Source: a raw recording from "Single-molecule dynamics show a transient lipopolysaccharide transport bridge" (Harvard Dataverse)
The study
The authors film single dye-labelled subunits (LptA, B, C, D or E) of the machine that carries LPS from the inner to the outer membrane of bacteria, inferred to be live Escherichia coli. Other recordings in the collection use arabinose induction of LptC variants or an LptC-LptA fusion, or LpxC inhibition, with controls.

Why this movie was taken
It is one of many untreated recordings made at 0.1 s per frame for tracking. Yellow to white is LptC, the inner-membrane-anchored subunit (tag and dye unknown). Blue is cell bodies from one inverted phase-contrast still taken about 20 s earlier and repeated in every frame, so it cannot show change and may be offset. TIRF lights only the cell side next to the coverslip. 150 frames, 0 to 15.2 s, the start of a 51 s recording; no stimulus recorded. Spot-rich crop 30.7 µm wide, 0.080 µm per pixel, smoothed, static background subtracted, fixed contrast, no bleach or drift correction. Spots are diffraction-limited and can vanish by bleaching, blinking or leaving the lit zone; some may be dye on the glass. Brightness and spot counts are not comparable between movies.

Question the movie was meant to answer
Where are individual LptC spots, and how, if at all, do they move or change over time?

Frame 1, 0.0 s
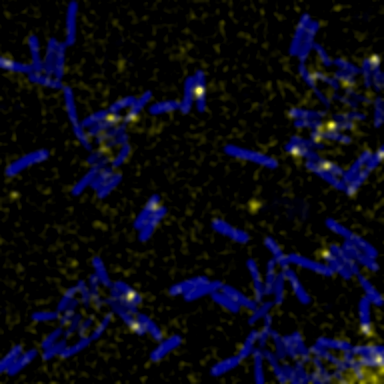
These rod-shaped bacteria, probably E. coli, are being filmed to see whether individual LptC molecules roam the inner membrane or stay in place. Other work shows that LPS is finished at the inner membrane, where the ATPase LptB, with LptF and LptG, extracts it and passes it to LptC. LptC is anchored there by a single helix, and its periplasmic domain hands LPS to LptA, which links to LptD/E in the outer membrane. An LptC free of that bridge should diffuse within the inner membrane, whereas one tied into a complete bridge should be held at both membranes and move very little. Mobility can therefore hint at assembly state, without proving it.

At the start, labelled LptC is sparse: roughly a dozen or more compact spots lie on or beside cells, along their sides and near some ends, while many cells show none. Because labelling is probably partial and TIRF reaches only the glass-facing envelope, a spotless cell does not lack LptC. The compact spots suggest little travel during one exposure, but a single frame cannot establish confinement. Two isolated spots lie away from any cell outline and are probably dye on the glass, a warning that immobility alone does not identify bridge-bound LptC.

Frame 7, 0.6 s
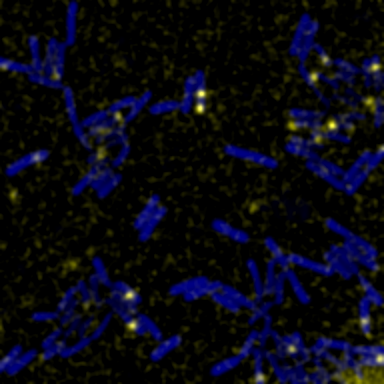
Two LptC populations, or one population seen in different states, are showing up: some molecules persist in one neighbourhood while others appear and vanish within a few tenths of a second. The brightest LptC of the right-hand cluster stays within about 0.1 µm, as bridge-bound protein might, but so does the isolated spot on the glass. The persistent LptC in the paired upper-centre cells and the two at lower left are looser, each wandering over about 0.4–0.6 µm in 0.6 s. A model single-helix protein in the E. coli inner membrane diffuses faster, at about 0.2–0.4 µm²/s [PMC4276291]. Slow local wandering could mean LptC docked on LptB/F/G, where its helix sits between LptF and LptG [PMC9972910], or mere confinement, since TonB is confined to about 0.27 µm radius [PMC5147803].

In the paired cells, a second LptC appears near one cell's end at 0.3 s and remains about 1.2 µm from the first. It may have diffused in and been captured, or its dye may simply have recovered from a dark state. A spot at the neighbouring cell's end is clear only at 0.1 s. Elsewhere, a spot near the pole of a central cell shifts about 0.6 µm and fades after 0.5 s. Bleaching, blinking and LptC diffusing away remain indistinguishable here.

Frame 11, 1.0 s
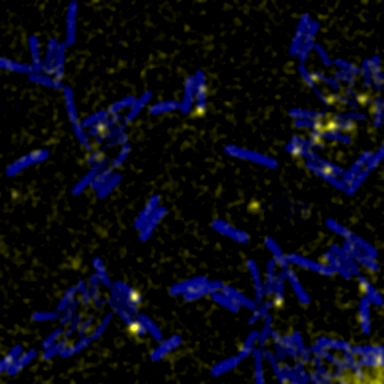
Much of the coming and going now looks like dye blinking rather than LptC travelling, so it is weak evidence for the two states I suggested at 0.6 s. In the paired cells, the LptC nearer the cell end goes dark at 0.7 s and returns by 0.8 s within about 0.2 µm. The upper LptC in the lower-left cluster is lost at 0.8 s and is back nearby at 0.9 s, though by 1.0 s it lies about 0.4 µm from its 0.6 s position. The off-cell spot also dims and recovers in place, so flicker needs no cell biology.

The brightest LptC in the right-hand cluster barely moves, within about 0.1 µm for 0.4 s, as bridge-bound LptC might. A nearby cell gains an LptC spot at 0.8 s that stays put through 1.0 s. No approach is visible, so dye recovery is as likely as diffusion and capture. Other spots are lost by 1.0 s, and bleaching, blinking or departure could explain that.

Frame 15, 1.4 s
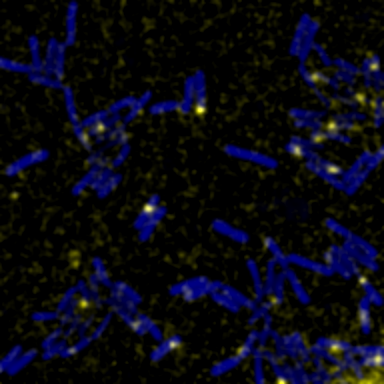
LptC shows small local shifts as well as prolonged holding. In the right-hand cluster, the brightest LptC stays within about 0.1 µm throughout, as bridge-bound protein might, while another LptC in a nearby cell moves roughly 0.4 µm and looks stretched along the cell axis at 1.4 s. It probably slid within the inner membrane during the exposure, though a second LptC lighting up beside it would look the same.

Signal loss still says little about release. The bright off-cell spot dims at 1.1 s and is gone from 1.2 s, probably because its dye bleached or went dark. The lower LptC of the lower-left pair likewise dims nearly in place, whereas the upper one lies about 0.4 µm inward before vanishing at 1.3 s, so local diffusion is possible there.

In the small central cell pair, LptC appears faintly near one end, then brightens and shifts about 0.5 µm inward between 1.2 and 1.4 s. Steps in successive frames suggest local diffusion in the inner membrane, or entry into the lit zone, more than capture at one site, though a second dye lighting up could contribute.

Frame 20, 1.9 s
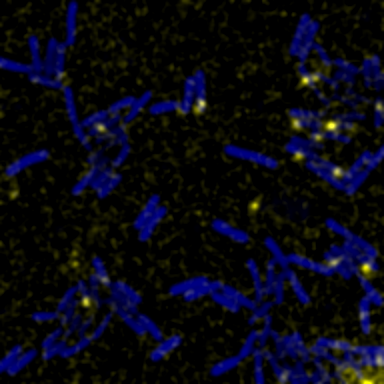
LptC stays local over this half second but much of it is not fixed: some molecules hold and others shift by several tenths of a micrometre. The brightest molecule in the right-hand cluster keeps within about 0.1 µm, as does one in the upper-left group, consistent with LptC held by a bridge to the outer membrane. The stretched LptC lower in the cluster becomes compact again, moves about 0.4 µm by 1.6 s, then stays within roughly 0.3 µm. That fits slow or confined diffusion, though two neighbouring molecules alternating could mimic it.

At the top of this cluster, a second LptC appears at 1.5 s, shifts about 0.3 µm toward the first, then remains a separate spot some 0.8 µm away. It may have slid briefly before being held. In the upper-centre paired cells, LptC fixed near the cell end is joined at 1.8 s by signal about 0.6 µm inward, which alone remains clear at 1.9 s. Because both coexist for a frame, a second molecule is as likely as a slide.

In the small central pair, LptC keeps its place until 1.8 s and is gone at 1.9 s. Without visible travel, bleaching or blinking is likelier than release. The off-cell spot lost at 1.2 s is clear again at the same place by 1.9 s, showing that a dark dye can recover and look like an arrival.

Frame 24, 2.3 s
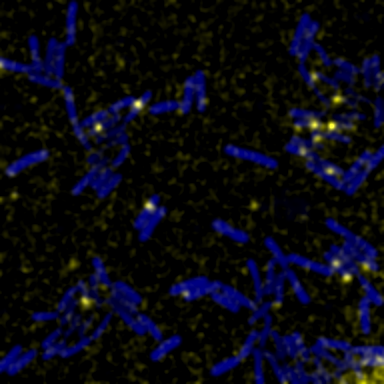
LptC is a mix of nearly fixed and slowly wandering molecules over this interval, and the clearest movement is a short creep inside one cell. The brightest molecule of the right-hand cluster and those in the upper-left and lower-left groups stay within about 0.2 µm, as expected for LptC held by a bridge. In a cell at the cluster's lower edge, one LptC shifts about 0.6 µm in small steps, dimming at 2.1 s. That is probably slow or hindered diffusion in the inner membrane, although a neighbour lighting up could contribute.

New LptC appears without a visible approach. One in the upper-left group at 2.0 s then holds within about 0.2 µm, while another in the right-hand cluster at 2.1 s goes on to wander about 0.3 µm. Dye recovery explains both arrivals as well as capture does. In the small central pair, LptC is back near an end by 2.3 s, which favours blinking over departure at 1.9 s.

In the upper-centre paired cells, LptC holds at its more inward site until 2.2 s and is almost lost one frame later, more like bleaching or blinking than gradual release.

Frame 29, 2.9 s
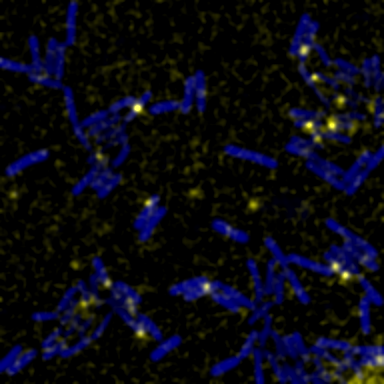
Two LptC behaviours are now easier to separate: lasting hold at one site, and apparent jumps that cannot yet be read as travel. The brightest LptC of the right-hand cluster barely moves, as in a bridge, and the newer upper-left one shifts about 0.3 µm by 2.4 s, then stops. By contrast, the older LptC in that group, fixed until 2.4 s, slides about 0.6 µm as it dims and is lost by 2.8 s, so a steady second or two need not mean lasting attachment. Beside the brightest LptC, signal appears to leap about 1.2 µm at 2.4 s and return by 2.6 s. Faint signal at both sites favours two LptC molecules alternating over one shuttling.

At the cluster's top, LptC shows at 2.6 s, then about 1.5 µm away at 2.7 s, where it stays. Fast diffusion then capture would fit, but so would a second dye lighting up. Two new lower-left LptC spots also hold without visible approach.

In the upper-centre pair, signal returns at 2.4–2.6 s but about 0.4 µm farther inward than at 2.2 s, so local movement or a neighbour is as likely as simple blinking. Two LptC molecules at the right cluster's lower edge vanish after 2.6 s, cause unresolved.

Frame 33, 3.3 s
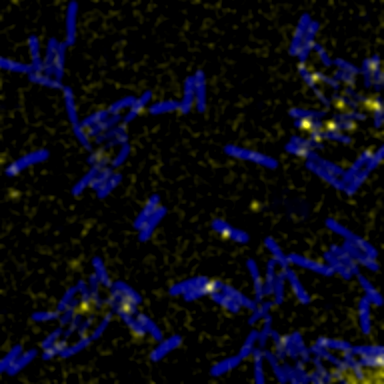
LptC still stays local, with some molecules fixed and others wandering a few tenths of a micrometre, and some brightness surges now suggest that labelled molecules are crowded close together. In the right-hand cluster, the left-hand bright spot becomes two dim lobes about 0.6 µm apart at 3.1 s, then one very bright spot at 3.2 s. Two LptC molecules may have briefly overlapped, but flickering neighbours would look similar, so this is not evidence of dimerization. Its bright neighbour stays within about 0.1 µm, as bridge-bound LptC might. At this cluster's outer edge, LptC strengthens from 3.1 s and is drawn out over about 0.7 µm at 3.3 s, from sliding in the inner membrane or a second molecule.

In the short isolated cell, LptC brightens as it shifts about 0.4 µm, without a visible long approach. The main upper-left LptC is steady through 3.2 s, then almost lost in one frame, which favours bleaching or blinking over gradual release. Two LptC spots in the lower-right group are lost one after the other by 3.2 s, cause unresolved.

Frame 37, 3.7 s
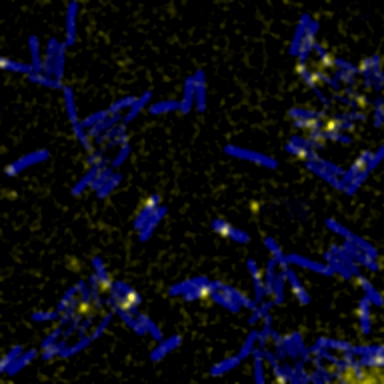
LptC shows its clearest sustained movement so far in the angled cells at the right-hand cluster's lower edge. One molecule shifts about 1 µm along the cell in 0.4 s, slowly at first, faster from 3.4 to 3.6 s, then slower again. Staying visible in every frame makes diffusion within the inner membrane, outside a complete bridge, more likely than blinking neighbours. One run does not imply directed transport.

By contrast, the cluster's brightest LptC stays within about 0.1 µm, as bridge-bound protein might. The drawn-out signal at the cluster's outer edge separates into two spots about 1 µm apart at 3.4 s, so the 3.3 s stretch was probably two molecules, not one sliding. One vanishes at 3.5 s, while the other shifts inward and then holds. In the lower-left group, two LptC also remain distinct from 3.4 s, their spacing varying between about 0.7 and 1.0 µm as each wanders.

LptC reappears near an end of the small central pair at 3.6 s without visible approach, so dye recovery remains as plausible as capture.

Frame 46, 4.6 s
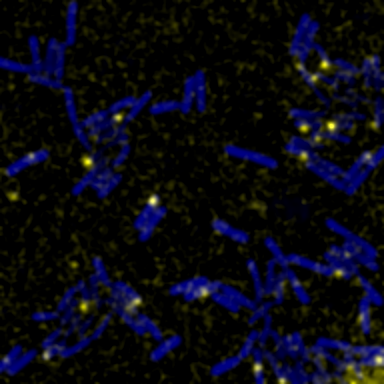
LptC in the short isolated cell gives this interval's cleanest sign of movement, because no other labelled molecule is visible in that cell. From 3.9 to 4.4 s it creeps about 0.7 µm toward the nearer pole, dimming as it goes, and lingers faintly there at 4.5 s before being lost. Slow inner-membrane diffusion probably explains this, with the loss due to dye failure or to passage round the curved pole out of the lit zone.

LptC in the angled cells, which made the 1 µm run, has now settled, staying within about 0.3 µm from 3.9 to 4.1 s. From 4.2 s two spots about 1 µm apart share that stretch of cell, and from 4.5 s only the one near the start of the run is left. With two labelled molecules probably present there, my 3.7 s case for one diffusing LptC is weaker, though still possible.

The brightest LptC of the right-hand cluster dims at 4.0 s and recovers within 0.1 µm, so it blinked rather than left, and the off-cell spot flickers in place just as deeply. LptC at the end of the small central pair likewise dims, then brightens by 4.3 s within about 0.3 µm, and one in the upper-left group strengthens almost in place. These look more like dye recovery than fresh capture into bridges.

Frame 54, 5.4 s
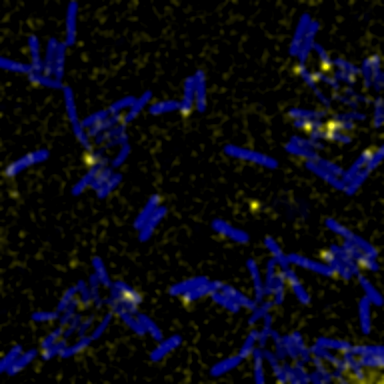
LptC again mixes fixed and wandering molecules, with one short slide that can be followed in successive frames. In the right-hand side of the lower-left group, one LptC moves about 0.7 µm along its cell, mostly from 4.9 to 5.1 s, then stays put. This looks like brief diffusion in the inner membrane followed by holding; whether it joined a bridge is a guess.

In the right-hand cluster, the brightest LptC stays within about 0.1 µm. Signal beside it seems to approach by about 1 µm, but two spots coexist there at 4.9 s, so alternating molecules explain this as well as travel does, and the final closeness need not mean binding. On the upright arm of the angled cells, the LptC left after 4.5 s also holds, within about 0.2 µm, through 5.4 s.

Two LptC spots appear in the lower-right group by 5.1 s and then hold, without visible approach. In the short isolated cell, LptC is seen again near the pole where it was last faint, from 4.7 to 5.2 s, so it had probably gone dark or slipped out of the lit zone. LptC in the cell at the cluster's lower left and at the end of the small central pair fades with shifts of no more than about 0.4 µm, favouring dye loss or blinking over departure.

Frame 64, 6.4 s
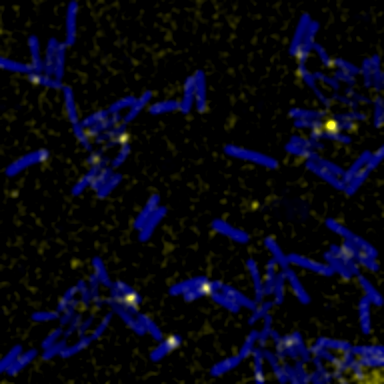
Several LptC molecules go dark and relight at the same site, so many apparent arrivals and departures are probably dye blinking at lasting sites. In the lower-left group, the LptC that slid before 5.2 s holds until 5.9 s, is almost lost by 6.2 s and is bright again at 6.4 s within about 0.3 µm. LptC at the end of the small central pair also returns from 5.6 to 5.9 s, supporting the blinking I favoured at 5.4 s.

In the right-hand cluster, the brightest LptC still barely moves, but from 6.0 s its signal rises by at least a quarter, probably because a second dye lit up or came within the same unresolved spot. Beside it, signal lies below at 5.4 s, to one side at 5.6 s and on the other side by 5.9 s. A nearby LptC may be roaming locally, but flickering neighbours would look the same.

In the lower-right group, an apparent 2 µm jump by 5.9 s is probably a second molecule, since that site was already faintly lit. LptC appears in three other cell groups at 6.4 s without visible approach, so capture cannot be inferred.

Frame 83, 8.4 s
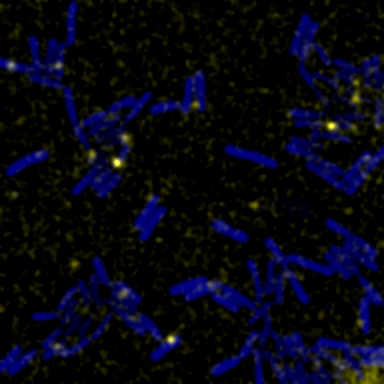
LptC again shows long holding at some sites, but one apparent hold gives way. In the lower-left group, the LptC that relit at 6.4 s shifts about 0.4 µm by 6.7 s and another 0.6 µm toward the group's centre by 7.0 s, then is lost. Signal returns at 8.4 s about 0.5 µm from that last position. Slow diffusion in the inner membrane would fit, so the pause guessed at 5.4 s need not have been bridge joining; a neighbouring labelled LptC could also explain it.

By contrast, LptC in the short cell below this group stays within about 0.1 µm until 8.0 s, as bridge-bound protein might, then dips and relights up to 0.3 µm away. The right-hand cluster's brightest LptC also stays put, but its surge ends after 6.9 s and it falls back to about its earlier level, with flicker. An overlapping dye that bleached or went dark would explain this without any loss of the original molecule.

In the upper-left group, one LptC is lost at 7.3 s and returns almost in place at 8.4 s. Another brightens near a faint 8.1 s spot, favouring dye recovery over fresh capture.

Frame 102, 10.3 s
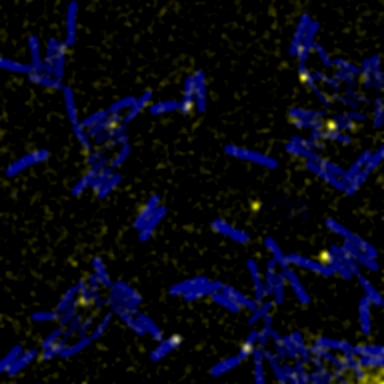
LptC keeps two kinds of behaviour, durable holding with dye blinking and frequent slow shifts within a cell. The right-hand cluster's brightest LptC stays within about 0.1 µm for the full 1.9 s, as bridge-bound protein might, though the off-cell spot also flickers in place throughout. In the small central pair, LptC relights near the usual end and then creeps about 0.6 µm inward between 8.6 and 10.0 s, flickering on the way, so that site is a patch it wanders in rather than a fixed anchor. LptC in the lower-central group goes dark and relights within about 0.4 µm, where dye recovery explains the return better than repeated capture.

LptC in the short cell below the lower-left group is dark at 9.7 s and by 10.3 s lies about 0.4 µm from its 8.4 s site, which weakens the bridge-like reading I gave it then. In the angled cells, LptC appears by 9.0 s, shifts about 0.6 µm along the cell between 9.7 and 10.0 s, then is lost. Another, where two lower-right cells meet, moves roughly 0.8 µm from 9.7 to 10.3 s. Slow inner-membrane diffusion probably explains both, unless neighbours alternate.

In the upper-centre pair, the 1 µm displacement at 10.3 s is probably a second LptC, since spots in both cells coexist at 10.0–10.1 s.

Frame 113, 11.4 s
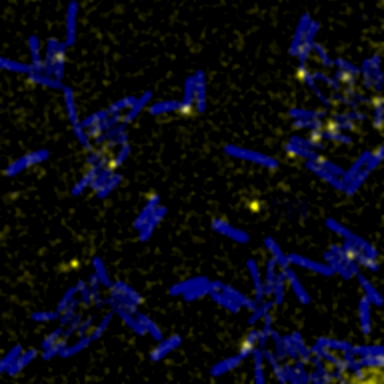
A few LptC molecules hold firmly here while most others wander by a few tenths of a micrometre, and several sites flicker without losing their occupant. The right-hand cluster's brightest LptC stays within about 0.1 µm, and the one in the upper-centre pair stays within about 0.2 µm from 10.5 to 11.4 s, as bridge-bound protein might. LptC at the cluster's top is lost at 11.0 s and back by 11.4 s about 0.3 µm away. In the short cell below the lower-left group it goes dark at 10.8 s, then relights almost in place at 11.0 s. Both favour blinking over release and recapture.

Two apparent leaps are probably molecules alternating. In the lower-right group, two spots about 2 µm apart coexist at 10.7 s, and the inner one then holds. In the right-hand cluster, a 1.4 µm shift at 11.2 s lands where faint signal already lay.

A more credible slide is in the angled cells, where LptC creeps about 0.5 µm along the cell from 10.5 to 10.8 s before vanishing.

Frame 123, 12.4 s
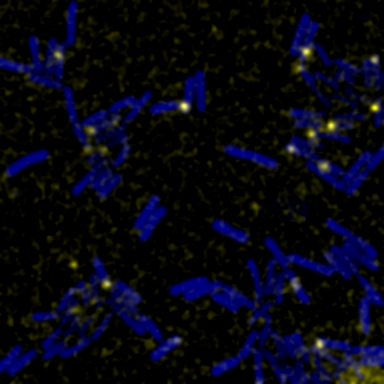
LptC again shows a few fixed sites among slowly wandering molecules, plus one short slide that can be followed. In the lower part of the upper-left group, one LptC moves about 0.8 µm from 11.4 to 11.7 s, holds until 12.1 s, then fades and is lost. Probably it diffused in the inner membrane and was briefly hindered; its loss may be bleaching or blinking rather than departure.

In the right-hand cluster, the brightest LptC stays within about 0.1 µm, as bridge-bound protein might, while its neighbour goes dark and relights within roughly 0.3 µm. At the cluster's top, LptC brightens about 2 µm away at 12.1 s while the original spot persists, so these are two molecules changing brightness. The original then creeps about 0.6 µm toward the newcomer by 12.4 s, dimming, without meeting it. An apparent 1.6 µm shift deeper in the cluster likewise lands on signal already faint at 11.4 s.

In the short cell below the lower-left group, LptC is dark at first, then relights at 11.9 s within about 0.2 µm of where it was at 11.0 s, near the same end. Dye recovery at a lasting site explains this better than arrival.

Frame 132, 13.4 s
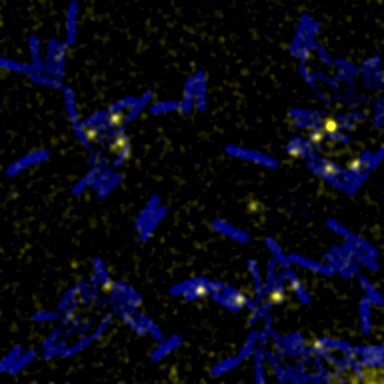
LptC in the angled cells gives this interval's best cases for diffusion. In the sloping arm, one bright LptC moves about 0.5 µm along its cell from 12.4 to 12.7 s, visible in every frame, then stays within about 0.3 µm. In the upright arm, another appears faintly at 12.8 s, then moves about 0.6 µm along the cell between 13.1 and 13.4 s as it brightens, passing through an intermediate site. Slow inner-membrane diffusion outside a complete bridge probably explains both. At the cluster's right edge, LptC shifts about 0.6 µm by 12.6 s, pauses until 12.9 s, then fades near a further 0.5 µm along, so that pause need not have been bridge binding.

The cluster's brightest LptC stays within about 0.1 µm while its brightness surges, perhaps an overlapping dye; its neighbour creeps about 0.5 µm, mostly after 12.9 s.

By 13.3 s LptC lights up at three lower-central sites and strengthens in the upper-left group, without visible approach. Dye recovery is at least as likely as capture, and this timing is probably coincidence. The upper-centre LptC, fixed until now, shifts about 0.4 µm as it dims by 12.6 s, so its dye may have failed or its hold may have loosened.

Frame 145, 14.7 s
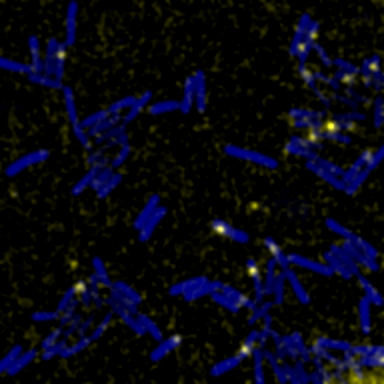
LptC gives two more credible slides, in neighbouring lower-central cells. One molecule bright at 13.4 s creeps about 1 µm along its cell by 14.3 s, shifting in small steps, then is lost; a single bright flash at 14.4 s lies about 0.6 µm back along the path, so a second molecule may be present. The other shifts about 0.5 µm by 13.9 s before fading. Slow inner-membrane diffusion outside a complete bridge probably explains both; closely spaced flickering molecules are possible. In the short isolated cell, LptC appears near one end at 13.6 s, brightens, shifts roughly 0.7 µm inward by 14.5 s and drifts slightly back, as locally diffusing protein might.

The right-hand cluster's brightest LptC dims after 14.1 s but stays within about 0.1 µm, so dye loss is likelier than release. The bright upper-left LptC spots vanish at different times, some after wandering 0.4–0.6 µm, favouring independent bleaching, blinking or local movement over a shared event.

At the far right, signal seems to run nearly 5 µm from 13.6 to 14.1 s, but its sites lie on different cells. Separate molecules are likelier, since LptC is anchored in its own cell's membrane.

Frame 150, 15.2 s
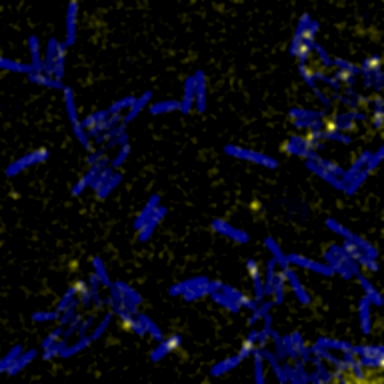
LptC ends this stretch with a few lasting sites, dye flicker and many molecules creeping locally. In the short isolated cell, the LptC that drifted back earlier continues about 0.5 µm to the pole by 15.1 s, dimming, then is lost. Slow inner-membrane diffusion fits the path, but bleaching or passage around the curved pole out of the lit zone could explain the loss. In the short cell below the lower-left group, LptC likewise creeps about 0.5 µm from the end as it brightens.

At the right-hand cluster's top, two LptC spots narrow their gap from about 1.4 to 0.8 µm by 15.0 s, then separate to about 1.1 µm. Both remain visible, so this is probably independent local movement without lasting pairing. The cluster's brightest LptC still stays within about 0.1 µm, as bridge-bound protein might, though the off-cell spot is just as fixed.

In the lower-central cells, LptC vanishes at 14.9 s as two spots light up elsewhere, so at least one must be another molecule. Over 15 s, mobility differs, but assembly state remains inferred.

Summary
LptC sits in the inner membrane and receives LPS extracted by LptB, F and G. It passes LPS to LptA, which leads to LptD/E in the outer membrane. In known models, a complete bridge ties LptC to both envelopes and should slow it, whereas LptC alone, or docked only on LptB/F/G, should diffuse. Over 15.2 s most labelled LptC that could be followed wandered slowly and locally. Its mean-square displacement on cells grew from about 0.03 µm² at 0.1 s to 0.11 µm² at 0.5 s, roughly 0.06 µm²/s, while the off-cell spots did not spread. A model single-helix protein diffuses at about 0.2–0.4 µm²/s [PMC4276291]. Clear slides covered about 0.7 µm at 4.9–5.1 s, 0.8 µm at 11.4–11.7 s and 1 µm at 13.4–14.3 s; one in an isolated short cell covered 0.7 µm at 3.9–4.4 s. The quicker 1 µm run by 3.7 s became doubtful when two spots shared its path from 4.2 s. A minority stayed fixed: the brightest right-hand-cluster LptC kept within about 0.1 µm from 0.0 to 15.2 s, and others held for about one to six seconds. Many sites went dark and relit nearby, as at 5.9–6.4 s and 10.8–11.0 s, so dye blinking probably produced much of the apparent coming and going. There was no stimulus, and no synchronized response was evident.

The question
Partly answered. Individual LptC spots lie along cell sides and near ends. Most creep within patches of about a micrometre, and a few are as still as dye on glass. In an LptD recording from the same collection, no followed spot moved beyond localization error, so most LptC here is looser than its outer-membrane partner there. The movie does not show bridge assembly or release: no partner is labelled, stuck dye is equally fixed, and neighbouring flickering molecules can mimic travel. Fast LptC would blur during 0.1 s exposures and break from its track, so slow molecules are probably over-represented and the diffusion estimate is a low one. State fractions and true lifetimes need tracking of many cells with bleaching and localization error measured.

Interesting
1. The longest-held LptC site is lit in every frame and surges in brightness twice, at 6.0–6.9 s and about 12.8–14.1 s, without moving. Several LptC molecules may share or neighbour one stable bridge site, though stuck dye could explain it, and the off-cell spot also flares. Confidence is low. Count bleaching steps and co-image LptD, with unlabelled-protein and fixed-cell controls.

2. Holding may be reversible. One upper-left LptC stayed nearly fixed until 2.4 s, then slid about 0.6 µm and was lost; a lower-left one paused, then moved and was lost after 7.0 s. This could mean transient partner binding or crowding rather than lasting assembly. Confidence is low to moderate. Use a longer-lived dye, dwell-time analysis, and LptC mutants unable to bind LptA.

3. Spots recur in crowded groups, while one long isolated cell at mid-field shows no distinct spot in any frame, although the short isolated cell does. Cells may differ in LptC abundance or dye uptake; chance and contact with the glass are also plausible. Confidence is low. Measure total LptC and labelling efficiency per cell, in epifluorescence and across many fields.

